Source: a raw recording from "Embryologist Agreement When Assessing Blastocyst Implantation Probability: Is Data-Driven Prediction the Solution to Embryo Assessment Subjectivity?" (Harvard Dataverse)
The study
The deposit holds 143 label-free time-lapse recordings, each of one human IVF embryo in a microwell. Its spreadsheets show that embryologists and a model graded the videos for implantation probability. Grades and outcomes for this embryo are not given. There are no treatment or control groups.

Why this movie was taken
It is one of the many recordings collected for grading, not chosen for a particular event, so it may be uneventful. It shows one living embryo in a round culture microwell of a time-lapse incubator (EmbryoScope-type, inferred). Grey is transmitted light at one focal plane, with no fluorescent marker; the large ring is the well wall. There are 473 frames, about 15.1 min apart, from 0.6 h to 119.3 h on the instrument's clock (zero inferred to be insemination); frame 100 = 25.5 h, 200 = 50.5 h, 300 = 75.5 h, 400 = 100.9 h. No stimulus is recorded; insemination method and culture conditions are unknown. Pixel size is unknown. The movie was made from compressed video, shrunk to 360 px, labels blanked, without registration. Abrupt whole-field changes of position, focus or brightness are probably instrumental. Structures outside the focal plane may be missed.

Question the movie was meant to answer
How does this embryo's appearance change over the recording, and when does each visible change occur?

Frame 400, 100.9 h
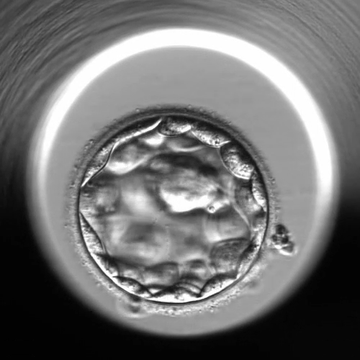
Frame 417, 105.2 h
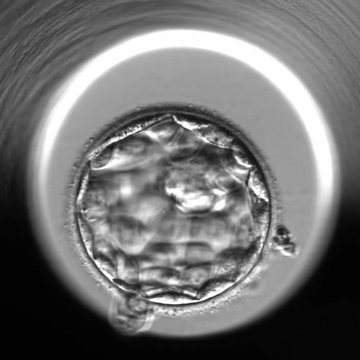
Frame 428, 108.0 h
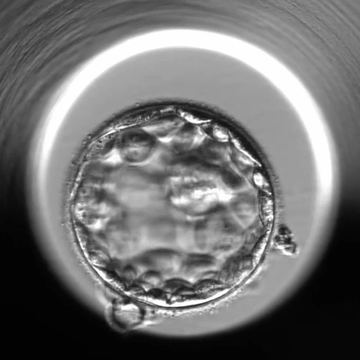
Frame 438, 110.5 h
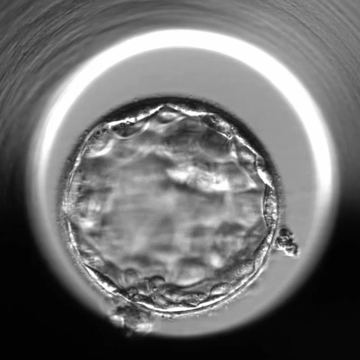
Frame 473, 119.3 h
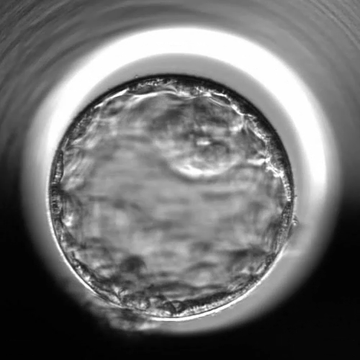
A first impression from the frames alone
Hatching starts through a small preformed-looking gap and stalls while the zona keeps stretching. Seen: material emerges at one site by 100.9-102.2 h, well before maximal expansion, and does not enlarge after about 105 h although the embryo later reaches about 1.8 times the egg's diameter. Inference: early emergence without a widening split suggests a pre-existing gap. The original polar-body patch was on the left, so the site lies some distance round the zona from it. Injection is often made about a quarter turn from the first polar body, so an injection track is worth testing, though insemination method is unknown and the angle is only a projection.

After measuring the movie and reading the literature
Embryo bulges early through its shell, then stalls
One human embryo pushed a small bulge of cells out of a single spot in its shell before it had fully swollen, and the bulge then hardly grew for about 11 hours while the embryo kept swelling, which fits a small hole already being there, although no hole was seen.

What could not be tested comes first. No hole is visible, there is no focal stack, and no clinic record says how this egg was fertilised. The cause is therefore inferred, from one event in one embryo, and none of three other movies clearly repeats it.

The event is real. Nothing protrudes from the lower-left zona at frame 399; at frame 400 (100.9 h) a rounded bleb is outside, soon lobed and cell-like, attached and changing shape. The field did not move or flicker then. The embryo was about 1.33 times the egg's diameter, and reached about 1.8 by the end.

The stall holds, with limits. In a fixed outer ring the changed area averaged 671 px at frames 405-409, 648 at 410-419, 844 at 430-439 and 786 at 440-449. One control sector stayed near zero; the other was raised by 73-173 px. So the bulge grew quickly, then by about a quarter at most up to 113 h. Later than that the zona itself enters the ring, and the stall is by eye only. Projection could hide growth toward or away from the lens.

Was there a ready-made gap? The visible rim looks continuous beside the bleb, which counts against it unless the opening is out of plane. In favour, the egg is nearly free of cumulus at 0.6 h and has its second polar body by frame 6. By ordinary practice that means injection, which punctures the zona. Granules at the bottom of the zona moved little up to frame 360, so the site maps back roughly 70 degrees in projection from the first polar body. That angle is weak: half of random sites would fit a loose quarter turn.

A deliberate opening is the main alternative source of a gap. HCUI_76 acquires a channel-like mark when its dish was handled, probably a laser cut. The main movie shows no comparable mark or handling before frame 471, though an out-of-plane cut remains possible. Ordinary hatching at a weak spot, cut off by the end of recording, is the strongest rival.

One attractive idea failed. Expansion paused for about five hours after the breach, but RYBC_852 also paused, without a clear breach.

The kind of event is known. PMC8933899, opened, describes a few trophectoderm cells herniating while expansion continued and cites Inoue 2019, unopened, for small-slit herniation after injection. Mouse embryos with small holes start early and then stop or become trapped (PMC5911372, PMC3606362). The record is silent on hatching, and the source paper was not read. What remains is a clear single example whose cause clinic records could settle.

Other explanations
1) Ordinary spontaneous hatching at a weak or thinned spot, recording ended before it widened (about 30%). For: no gap seen; hatching often starts with a few cells; the embryo left view unhatched. Against: emergence before maximal stretch and about 11 h with little growth.
2) Deliberate opening by laser, assisted hatching or biopsy (about 12%, part of the 'pre-existing opening' 65%). For: HCUI_76 acquires a channel-like mark with handling, so openings were probably made in some embryos. Against: in the main movie no shift above 1.5 px between frames 2 and 471, largest brightness step before 471 only 1.42 grey levels against about 15 in HCUI_76, and no mark in the lower-left zona. An out-of-plane or pre-recording opening is not excluded.
3) Debris outside the zona (<3%). Against: appears between frames, stays attached, cell-like lobes change shape. No focal stack to close this.
4) Drift, focus or projection artefact (<3%). Against: no field shift or brightness step at frame 400.
5) Hole left by a sperm after conventional insemination (<3%). A mouse paper proposes it (PMC5911372); the denuded egg argues against it.

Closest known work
PMC8933899 (opened), the nearest paper opened: human EmbryoScope study of IVF, ICSI and TESE-ICSI blastocysts. Same: some embryos herniated one or a few trophectoderm cells and expansion continued in all those cases; it suggests the injection pipette's small hole as a mechanical cause of smaller ICSI blastocysts. Different: the passages read do not follow a bulge over time or map its site.
Inoue et al. 2019, J Assist Reprod Genet (NOT opened; not found; known from PMC8933899's text and reference list): ICSI blastocysts with herniation through a small slit and failed complete hatching. Different: frozen-thawed, and blamed on insufficient expansion, whereas this embryo expanded to about 1.8x.
PMC5911372 (opened): mouse parthenotes with a drilled hole of about 5 microns began to emerge as a small mass that stopped, then hatched suddenly elsewhere. Different: mouse, deliberate hole.
PMC3606362 (opened): mouse; 10-micron laser openings gave early hatching and more entrapment.
PMC13025827 (opened): human day-3/4 laser openings used so cells herniate by day 5-6; relevant to rival 2.
Left as new: only the timing and projected angle in one embryo; no new mechanism.

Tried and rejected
Gradient circle search mis-sized the egg; replaced by robust fit. Whole-rim polar rotation had low correlations and scattered angles (-20 to +29.5 degrees) after frame 85; local tracking contradicted large turns at the bottom, but left, top and late templates were unreliable. Background subtraction and local texture were dominated by the well edge. Log high-pass difference beyond r=112 gave 965-1,549 px at frames 407-435 but merged with background from about 438; the outer ring with controls extended this to frame 449. High gain did not reveal the gap. Hole width not measurable. Pause as a sign of venting: rejected, since RYBC_852 paused too. BDQW_578 late fits failed.

